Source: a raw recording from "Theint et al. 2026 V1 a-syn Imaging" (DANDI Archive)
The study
Lewy body dementias involve alpha-synuclein aggregates in cortical neurons and impaired visual perception. The authors inject primary visual cortex (V1) of Thy1-jRGECO1a mice with alpha-synuclein pre-formed fibrils, which seed aggregates, or a control solution, then image the awake mice through a cranial window over the following months.

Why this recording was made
It is one of many sessions, with a black screen or drifting gratings, collected to compare neuronal activity between groups and over time. Here awake, head-fixed mouse 595 faces a black screen 3 months after injection, with no visual stimulus; the file does not say which injection it got. The field is in upper layers of V1. jRGECO1a, a red calcium indicator, brightens when neurons and their processes fire; this channel does not show aggregates. Left: fluorescence. Right: rise above baseline (dF/F against each pixel's 30th percentile, black 0% to white +60%); faint flickering grain is photon noise. The clip is a 60 s excerpt from a 10 Hz recording, 4 raw frames averaged per frame (0.4 s), so fast events are blurred. Pixels are 1.1 µm. Frames were aligned sideways; motion in depth and bleaching are uncorrected.

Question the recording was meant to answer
What spontaneous activity do V1 neurons and their processes show without visual stimulation, where and when, and does it differ between injection groups?

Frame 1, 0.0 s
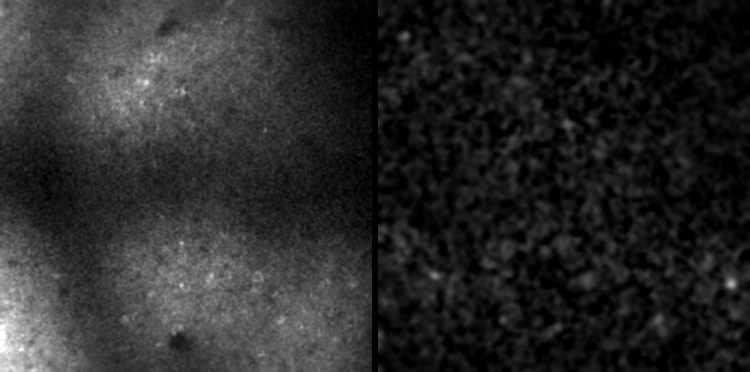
These are upper-layer neurons of primary visual cortex in an awake mouse, embedded in neuropil, a dense felt of dendrites and axons. In Thy1 lines, mainly excitatory pyramidal cells carry the indicator. When such a cell spikes, voltage-gated channels admit calcium, which binds jRGECO1a and brightens it; buffering and pumps then clear the calcium. In V1 of anaesthetised Thy1-jRGECO1a mice the signal halves within about 0.11–0.18 s (PMC6181368), so brief bursts should appear here as flashes of a frame or two. Without visual input, V1 is still driven by recurrent, thalamic and long-range cortical input and by arousal and movement. The recording asks how much of this internally generated firing remains three months after injection, although this mouse's group is unknown and any aggregates are invisible.

The resting fluorescence shows diffuse neuropil, a few faint ring-like somata, as expected of an indicator kept out of the nucleus, and bright puncta. The puncta may be processes cut in cross-section, or unresponsive indicator accumulated in lysosomes, which is known for jRGECO1a (PMC4846379). The broad dark bands are probably shadows of overlying vessels, where activity will be harder to detect; the small dark holes may be vessels passing through the plane.

At this moment the network is mostly quiet. Only a few isolated, soma-sized or smaller spots rise modestly above baseline, the clearest near the lateral edge of the lower neuropil patch, with no shared neuropil rise. The weakest could be photon noise.

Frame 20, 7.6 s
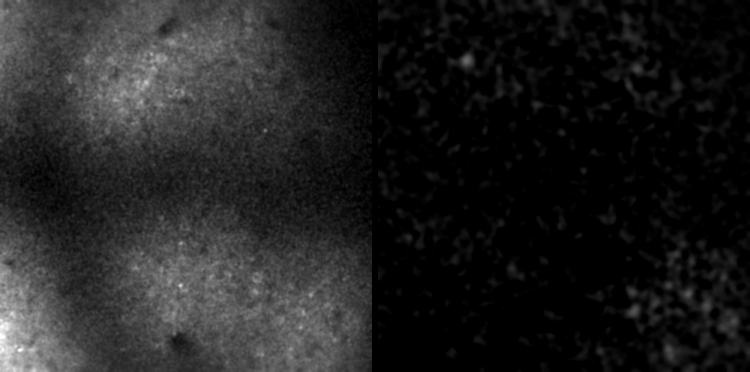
The neurons fire sparsely, but not always one at a time. At 0.8 s four sites within about 50 µm of each other in the lower patch brighten together; one stays bright at 1.2 s while the rest fade, as expected if calcium clears after short bursts. One upper-patch soma is then raised in every frame from 2.4 to about 4.4 s, with peaks at 2.8 and 3.6 s. For an indicator this fast that means repeated spiking, probably two bursts. A lower soma fires alone at 5.2 s. At 6.8 s it lights again together with two upper somata, one reaching the top of the scale, in the strongest event so far. Weak local recurrent input or fluctuating arousal probably selects which cells fire.

At 5.6 s the whole field, shadowed bands included, loses about 13% of its light, and a smaller dip follows at 7.2 s. Rings and puncta keep their pattern, so a depth shift is not needed; a brightness change or a shared pause in neuropil input could do it. By 7.6 s one upper soma is raised, and the lower lateral corner shows a patchy rise that may be local neuropil activity.

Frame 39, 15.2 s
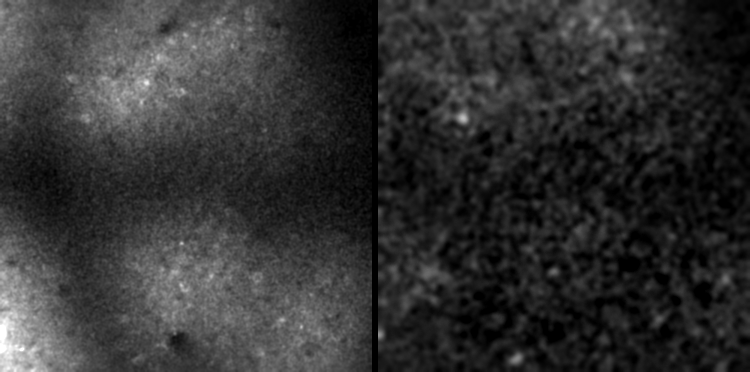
The neurons move between single firing and brief episodes in which several scattered cells are active together. At 8.8 s and again at 10.8–11.2 s, a handful of compact, soma-sized sites brighten. The cell at the near edge of the lower patch is raised for two frames both times, while the upper-patch participants mostly differ, suggesting loosely shared drive, perhaps arousal or recurrent input, rather than one fixed ensemble. The upper soma active from 2.4 to 4.4 s takes part again at 10.8–11.2 s, with calcium in cytoplasm around a dark nucleus.

At 10.0 s the whole field, even the shadowed bands, loses about 12% of its light in nearly equal proportion, with rings and puncta unchanged. That is more like a field-wide brightness change or shared neuropil pause than a shift in depth.

At 14.4 s one lower-patch soma flashes strongly and is almost gone a frame later, a typical short burst. Three upper somata then rise together at 14.8 s; one strengthens by 15.2 s while the other two fade, against a diffuse rise of several percent that is strongest in the upper patch. This may be shared neuropil activity, because the resting pattern stays the same.

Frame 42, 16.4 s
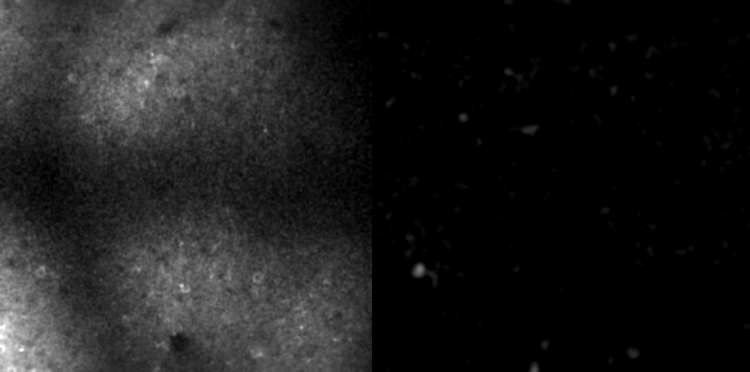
The diffuse rise drains away while single cells keep firing, so there is no lasting network-wide burst. The upper soma active at 15.2 s is already much weaker at 15.6 s, consistent with calcium clearance after a short burst, though a faint spot persists there at 16.4 s. By 16.0 s a site at the far edge of the lower patch, cut by the border of the field, has brightened, and it stays raised at 16.4 s, probably from continued spiking.

At 16.4 s nearly the whole field falls by about 10% in one frame, shadowed bands included, as at 10.0 s. Rings and puncta keep their usual pattern, so this looks like a brightness change or a shared drop in neuropil calcium, and the plane need not have moved. Against this background a few compact sites stand out. The strongest matches a ring-shaped soma in the lower corner on the side away from the lateral edge, with calcium-bound indicator in cytoplasm around a dark nucleus. It was already weakly raised at 16.0 s and brightens further while its surroundings dim, so it probably fired.

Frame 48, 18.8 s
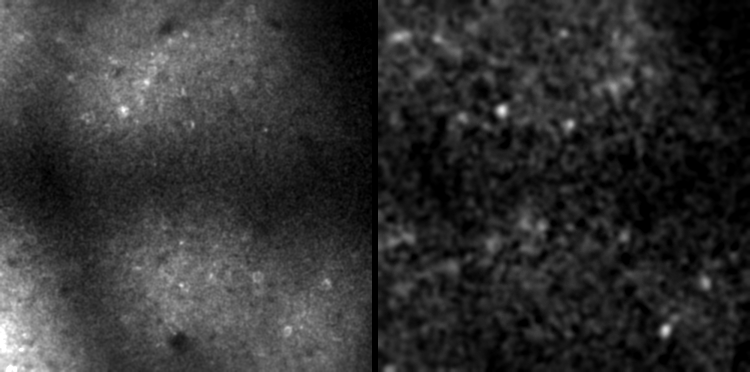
Firing passes from cell to cell and then becomes more concurrent. An upper-patch soma brightens at 16.8 s and fades slowly through 18.0 s, too long for one brief transient unless clearance is slow, so it probably kept spiking. A second upper cell rises at 17.2 s, dips, then peaks at 18.0 s, suggesting two bursts.

At 18.4 s another upper cell and two lower-patch somata, on the side opposite the earlier ring-shaped cell, are active together. One of these lower cells, already building at 18.0 s, peaks as a bright cytoplasmic ring around a dark nucleus and is clearing by 18.8 s; the other two stay bright. Shared recurrent or arousal-related drive could explain the overlap, but chance could too.

From 18.0 s a diffuse rise also builds, clearest in the upper patch by 18.8 s. Rings and puncta again come and go, so neuropil activity and returning focus cannot be separated. The ring-shaped soma of 16.4 s faded within a frame, which leaves its firing unresolved.

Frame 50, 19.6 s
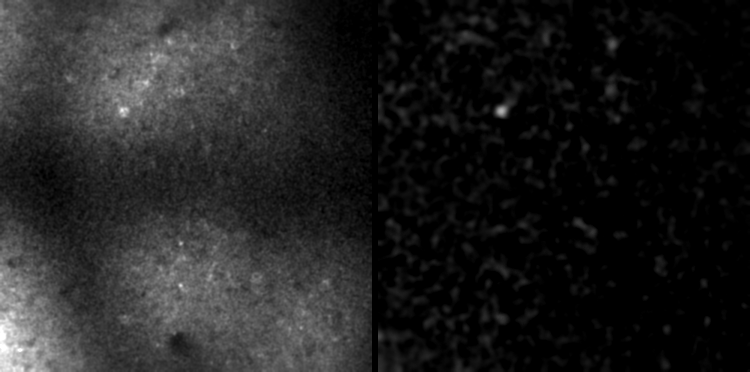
The brief co-activation breaks up and leaves one clearly active neuron, so these cells shared at most a short window of drive. The upper-patch soma that was strongest at 18.8 s weakens at 19.2 s yet stands out again at 19.6 s while its surroundings darken. A uniform loss of light would not spare it, so it probably kept spiking or fired again. The faint tail beside it may be a process, but is near the noise.

Its upper neighbour fades to a weak, elongated signal by 19.2 s and is lost by 19.6 s. Of the lower lateral pair, one is nearly gone by 19.2 s; the other still glows then, probably with a few further spikes, and disappears by 19.6 s, consistent with calcium clearance.

The diffuse rise collapses too, first on the lateral side, then almost everywhere, shadowed bands included: the field loses about 9% of its light in 0.8 s. Calcium in neuropil could clear that fast with this indicator, and a field-wide brightness change would look the same. The resting pattern of rings and puncta changes only slightly, so a large shift in depth is unlikely.

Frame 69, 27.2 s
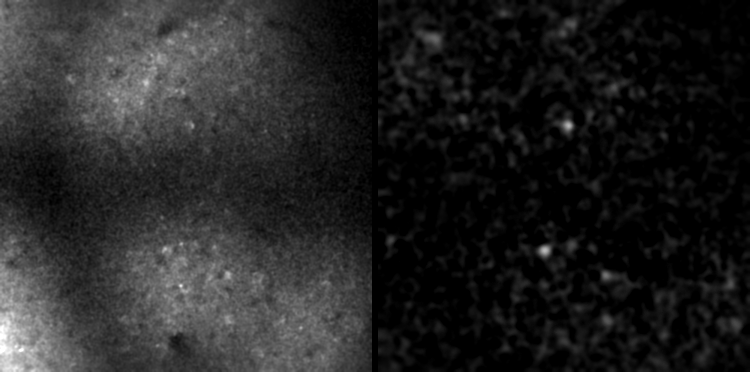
Firing alternates between single cells and brief groups, with no lasting ensemble. The upper soma of 19.6 s is lost by 20.4 s as the field dims by about 10%, shadowed bands included. At 21.6 s four upper-patch cells within about 80 µm light up together; three are almost gone a frame later, while the fourth, already raised at 21.2 s, fades more slowly. Shared local drive could recruit such a group, but so could chance.

A small upper-patch site, only flickering until 22.4 s, jumps at 22.8 s and stays bright through 24.0 s, so it probably spiked repeatedly. Two more upper cells join it at 24.0 s. At 24.4 s another upper cell reaches the top of the scale, alongside the lateral lower soma that fired at 18.4 s, and a further upper cell follows at 24.8 s.

A ring-shaped soma near the large dark hole then builds from 25.6 s, peaks at 26.0 s and fades, while the lateral lower soma fires again at 26.0 s. Two upper cells take over at 26.8 s, and by 27.2 s one upper and two lower sites are active. The diffuse signal changes little over this stretch.

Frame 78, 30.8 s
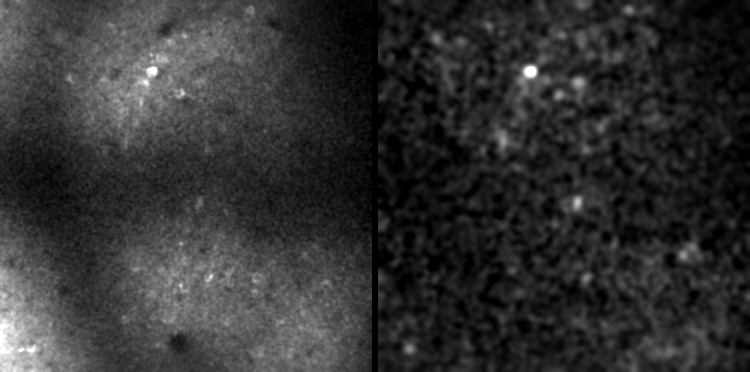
The neurons go from sparse turn-taking through a quiet lull to the largest response so far. The lower cell of 27.2 s brightens slightly at 27.6 s and is still raised at 28.0 s, so it probably kept spiking, then is lost. By 28.8 s most of the field is a few percent below its usual level and no cell is clearly active; since rings and puncta are little changed, true quiet is plausible.

Activity reappears in the upper patch at 29.6 s. Two close neighbours are raised at 30.4 s but lost at 30.8 s, when a compact soma about 20 µm away reaches the top of the scale. It probably fired a dense spike burst; the same site responded at 6.8 s and was weakly raised at 28.4 s. Several weaker sites join, including one in the shadowed band also raised at 28.4 s, suggesting repeated firing.

A diffuse rise of about 6–8% spreads through both patches and the band at 30.8 s. The resting pattern outside the active cells stays in place, so a brief shared drive to cells and neuropil fits at least as well as a brightness shift, and a change of focus is not needed.

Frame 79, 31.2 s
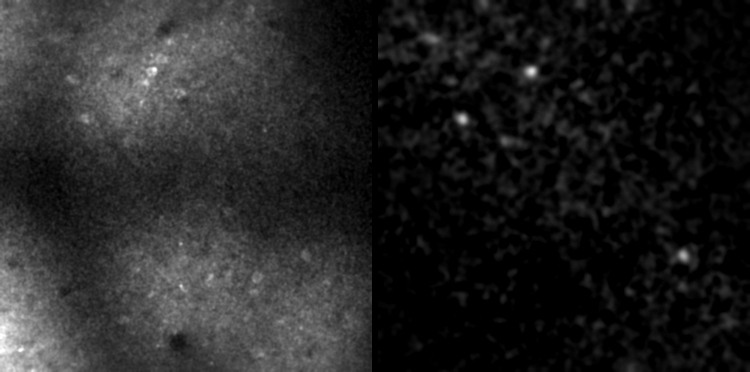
The shared episode breaks up within 0.4 s, leaving a few separate neurons active. The cell that reached the top of the scale is dimmer but still clearly raised; with an indicator that halves in under 0.2 s, so much remaining signal suggests some further spikes. Its weaker companions, including the site in the shadowed band, are almost all lost, so they probably fired less.

Another upper-patch soma, roughly 100 µm away, brightens from near baseline. In the lower patch, a lateral site that was a weak, diffuse smudge becomes a compact, soma-sized signal. These cells could be firing slightly later in the same episode, or independently.

Both somata also become visible in the resting fluorescence, as expected when calcium fills their cytoplasm. The surrounding field returns from its brief rise to about its usual level, and the pattern of rings and puncta away from the active cells is unchanged. A shift into focus is therefore a weaker explanation than firing.

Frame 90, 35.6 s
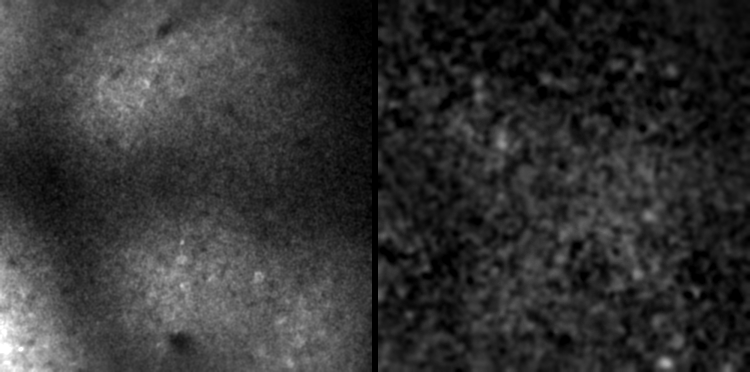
Two neurons fire strong bursts before the network returns to turn-taking. At 31.6 s the upper soma that appeared at 31.2 s climbs to the top of the scale, and a lower soma near the far edge, about 320 µm away, flashes just as brightly. The upper cell stays bright through 32.4 s, the lower one declines until 32.8 s; both outlast a single short transient, so they probably kept spiking. The cell that dominated at 30.8 s and the lateral lower soma fade meanwhile.

At 33.6 s two other lower sites are active. The more lateral one persists at 34.0 s and brightens again at 34.4 s, which suggests a second burst rather than slow clearance. A few weak upper sites join at 34.0 s, and the upper soma of 31.6 s returns at 34.4 s.

By 34.8 s distinct cells are nearly absent. By 35.6 s a diffuse rise spreads through the centre, reaching about 16% in the shadowed band but only a few percent in the patches. Neuropil input need not favour a vessel's shadow, and the lower pattern blurs slightly, so small movement or a changing shadow is likelier. Only one compact lower site stands out clearly.

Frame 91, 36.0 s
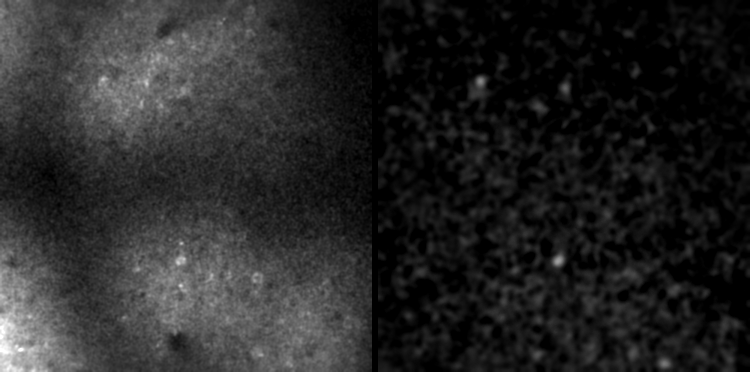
One lower-patch neuron probably fires a short spike burst as the diffuse rise around it collapses. Its soma was already visible at 35.6 s, with at most a trace of a rise near the noise. By 36.0 s it is compact and clearly brighter, as expected when calcium enters during spiking and binds jRGECO1a. The small punctum beside it and the neighbouring ring-shaped soma stay in view without a comparable rise, which makes firing more convincing here than a simple change of focus.

An upper-patch soma, faintly raised before, also strengthens, and a second, weaker site joins it. Shared drive could link these cells, but so could chance. The lower site that stood out at 35.6 s persists faintly, consistent with calcium clearance.

The diffuse signal falls within 0.4 s, including in the shadowed band, while cells brighten individually. This favours tissue movement or a brightness shift over neuropil activity ending, though some loss of shared input cannot be excluded.

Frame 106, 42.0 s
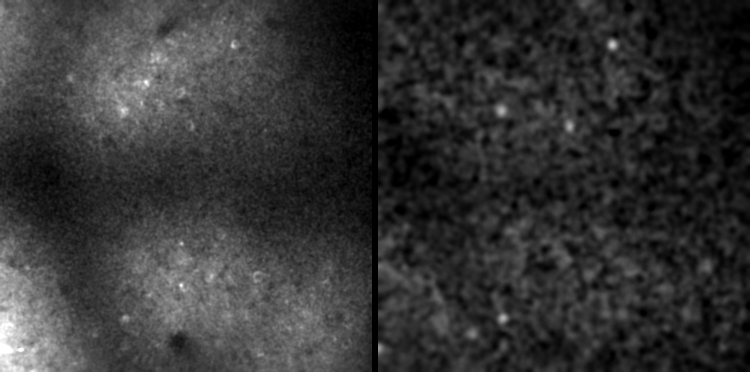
The neurons move from one sustained burst, through dim lulls, into another loosely overlapping episode. A soma near the lower patch's far edge is raised at 36.4 s and stays raised through the 8% field-wide dip at 36.8 s, when the lower soma of 36.0 s is lost. It peaks at 37.2 s, so it probably spiked for most of a second. At 38.0 s an elongated lower site is active, one of the group that lit together at 0.8 s. Two more dim frames follow at 38.4–38.8 s; rings and puncta again keep their pattern.

In the upper patch, one soma is bright from 39.2 to 40.0 s and reaches the top of the scale at 39.6 s, a strong burst that has cleared by 40.4 s. At 40.8–41.2 s two neighbours bordering the shadowed band rise in quick succession, and a lower cell near the large dark hole fires. The same or an adjoining cell is bright again from 41.6 s, and three upper cells join it at 42.0 s. Recurrent or arousal-related drive could explain the overlap, but so could chance.

The accompanying diffuse rise is about 6% and spans the band, so neuropil input and a brightness shift remain inseparable.

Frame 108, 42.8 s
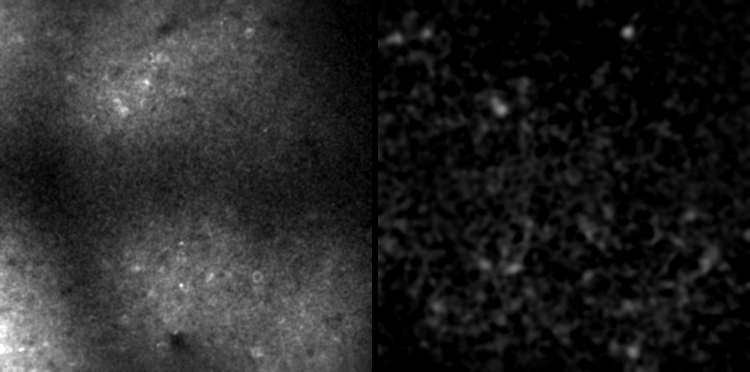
The loosely shared episode breaks up at different rates in different cells, so its members were not held in one common burst. Of the three upper sites raised at 42.0 s, two are lost by 42.4 s and the third is only a trace. The lower cell near the large dark hole, bright since 41.6 s, stays raised until 42.4 s, which suggests further spikes, and is largely gone by 42.8 s, as expected once they stop.

About 25 µm from one lost upper site, a different soma rises at 42.4 s and stands out more clearly at 42.8 s, probably through continued spiking. Another of the three upper sites returns at 42.8 s as an elongated signal, which could be a second burst or an adjoining cell.

By 42.8 s the diffuse rise of the preceding frames is gone and the field is back near its usual level, with the upper edge lowest. Rings and puncta away from these cells keep their pattern, including a ring-shaped lower soma that shows no matching rise. Movement in depth is therefore not needed to explain the swap, although a small local shift cannot be excluded.

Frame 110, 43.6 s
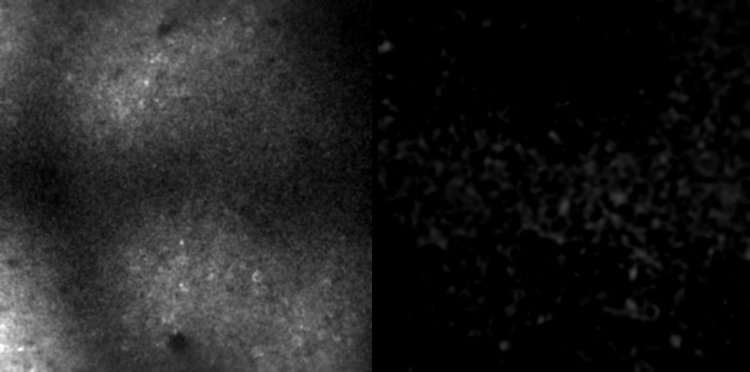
The neurons drop from turn-taking into another apparent lull. The upper-edge soma that brightened through 42.8 s is lost by 43.2 s, while its elongated neighbour leaves only a trace, gone by 43.6 s. Calcium clearance after short bursts is enough to explain this staggered loss, since the indicator follows calcium within a frame and the pattern of puncta and rings has not changed.

The two brighter neuropil patches dim, the upper first and most completely: by 43.6 s it is about 8% below its usual level and the lower patch about 6% below. The shadowed band stays at its usual level. This difference is too broad to be photon noise. It could mean that neuropil calcium falls in the patches, or that the overlying shadow is lightening slightly as the tissue or vessel changes.

In the lower patch, the ring-shaped soma stays visible with only a weak, partial rise. A faint ring with a tail nearby could be a soma and process, but it is near the noise. No cell clearly fires, so this may be a genuine brief quiet, though the dimming alone cannot prove it.

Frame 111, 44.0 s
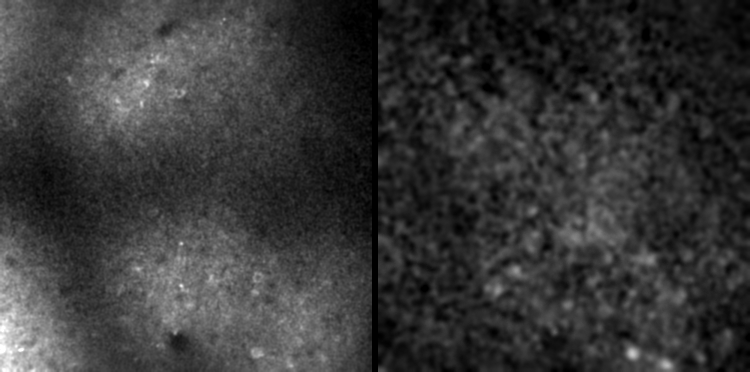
Two neighbouring neurons near the far edge of the lower patch fire together as the lull ends within 0.4 s. Each goes from no clear rise to a compact, soma-sized signal well above its surroundings, about 40 µm apart. Both have been active before, but separately: one at 35.6–36.0 s, the other from 36.4 to 37.2 s. Shared input could recruit them together now, or their timing could coincide by chance.

Two weaker sites on the opposite side of the lower patch rise modestly, perhaps cells or processes with a few spikes.

The neuropil brightens by about 15% everywhere in a single frame, and the shadowed band rises most above its usual level. Rings and puncta keep their pattern, so a large shift in depth does not explain it. A broad burst of input to dendrites and axons could do so, since several cells fire in the same frame. A field-wide change in brightness could produce the same step, and the stronger rise in the band again hints that its shadow is lightening. The faint ring with a tail is gone, in keeping with noise.

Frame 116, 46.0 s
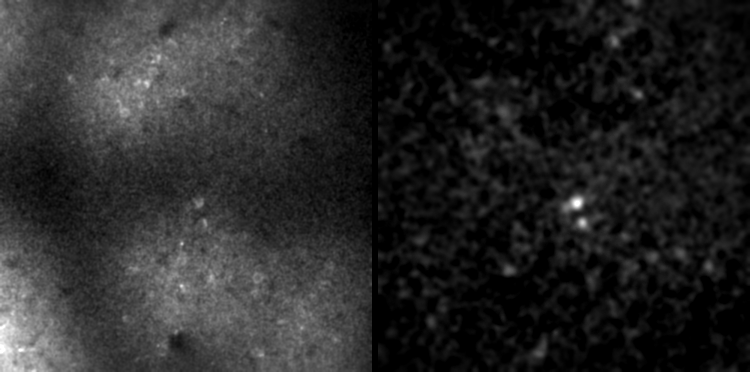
The neurons enter one of their busiest episodes. At 44.4 s at least six cells across both patches are raised at once, and an upper-patch soma reaches the top of the scale while the punctum beside it hardly changes, which favours a dense spike burst over a change of focus. The field stays about 10% above its usual level from 44.0 to 45.2 s, so shared input to cells and neuropil is possible; a sustained brightness change would look similar. The top-scale cell has lost most of its signal by 44.8 s, as this fast indicator should after a single burst. Of the two lower far-edge cells, one stays raised through 45.2 s, so it probably kept spiking; the other fades steadily.

A soma bordering the shadowed band builds from 44.8 s, reaches the top of the scale at 45.6 s and stays bright at 46.0 s, when a neighbour about 22 µm away joins it. The same two rose in quick succession at 40.8–41.2 s. This repeat favours shared local input or recurrent drive over chance alone. The field has returned to its usual level by 46.0 s, and a mild change in the upper patch's pattern suggests slight movement.

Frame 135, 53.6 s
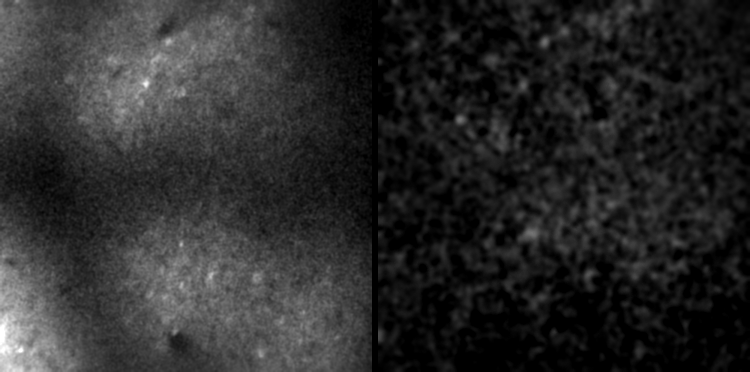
The neurons pass through another quiet stretch and return to sparse firing in which some cells keep coming back. The pair bordering the shadowed band is still raised at 46.4 s and lost by 47.2 s, when the patches are a few percent below their usual level.

At 48.4 s two close sites near the far edge of the lower patch are modestly raised. At 48.8 s the band-bordering soma fires again together with an upper cell, and a streak about 50 µm long shows beside it for one frame. It could be a dendrite or axon, but the shadow makes it noisy. One upper soma is then raised repeatedly from 49.2 to 51.6 s, suggesting sustained spiking; another upper cell fires at 50.8–51.2 s. At 52.0 s a ring-shaped lower soma and the upper soma last bright at 31.6 s rise together, the upper one staying raised until 53.6 s. At 52.4 s a lower soma near the far edge responds most strongly, then fades.

The diffuse rise from 48.0 s favours the centre, up to 20% in the shadowed band, while the lower edge often stays dark. This uneven pattern fits a lightening vessel shadow or slight tilt better than neuropil input.

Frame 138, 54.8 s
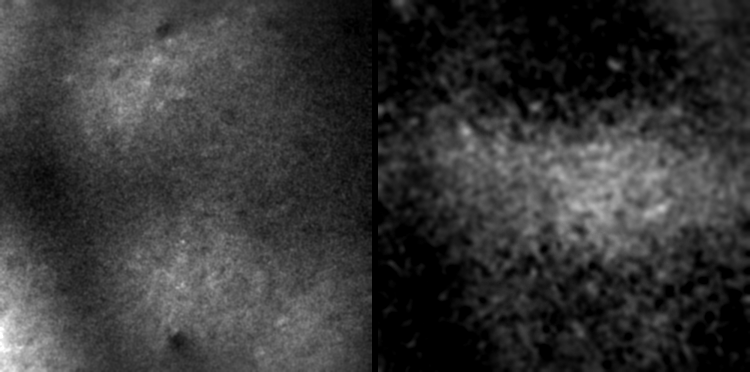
Two upper-patch neurons fire briefly before the tissue shifts. At 54.0 s the compact soma that was active on and off from 49.2 to 51.6 s rises clearly again, along with a weaker site near the patch's far edge. Both are lost by 54.4 s. Calcium clearance after a few spikes is enough to explain this, and the resting pattern was still intact at 54.0 s, so the rise is probably real firing; movement may have hastened the loss.

A broad rise then builds over 0.8 s, centred on the shadowed band, which gains about 20% at 54.4 s and nearly 40% at 54.8 s, while the upper edge and lower lateral corner fall below baseline. Neuropil input need not follow a vessel's shadow, and puncta and rings blur in both patches, more than at any earlier moment. The tissue has therefore probably moved or tilted, changing how the overlying vessel blocks light; a change in vessel calibre is another possibility. The band's dim baseline also makes a small gain in light look large. This supports a similar reading of earlier centre-weighted rises.

By 54.8 s only small sites stand out, including an elongated one in the band, so firing there is uncertain.

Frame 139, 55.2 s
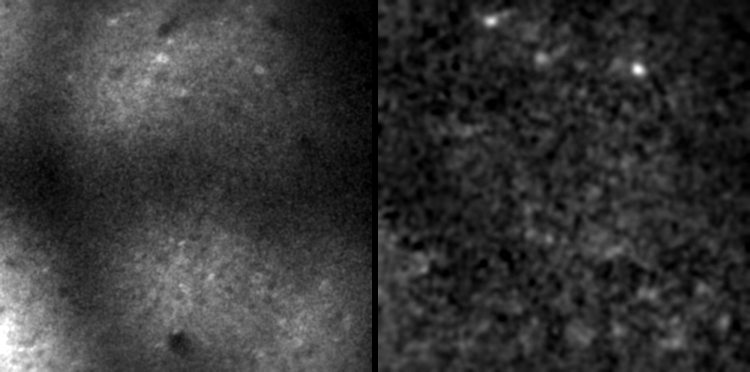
One upper-patch neuron probably fires a short spike burst as the tissue settles back toward its usual position. Its compact soma, with no clear rise at 54.8 s, now stands well above baseline and is visible in the resting fluorescence. The weak site beside it at 54.8 s leaves only a faint smudge, so this is a separate neighbour rather than the same signal growing. A second site near the upper edge, with a short tail that may be a process, is also clearly raised, and a third is weaker. Loosely shared drive could recruit them, but all three come into view as nearby puncta sharpen, so returning focus may account for part of the rise, especially in the weakest.

The band's broad rise vanishes within 0.4 s while the dark upper edge recovers toward baseline. These simultaneous opposite changes strengthen the case for tissue movement or tilt over neuropil firing. The elongated site in the band disappears with that rise, so it was probably not a firing cell.

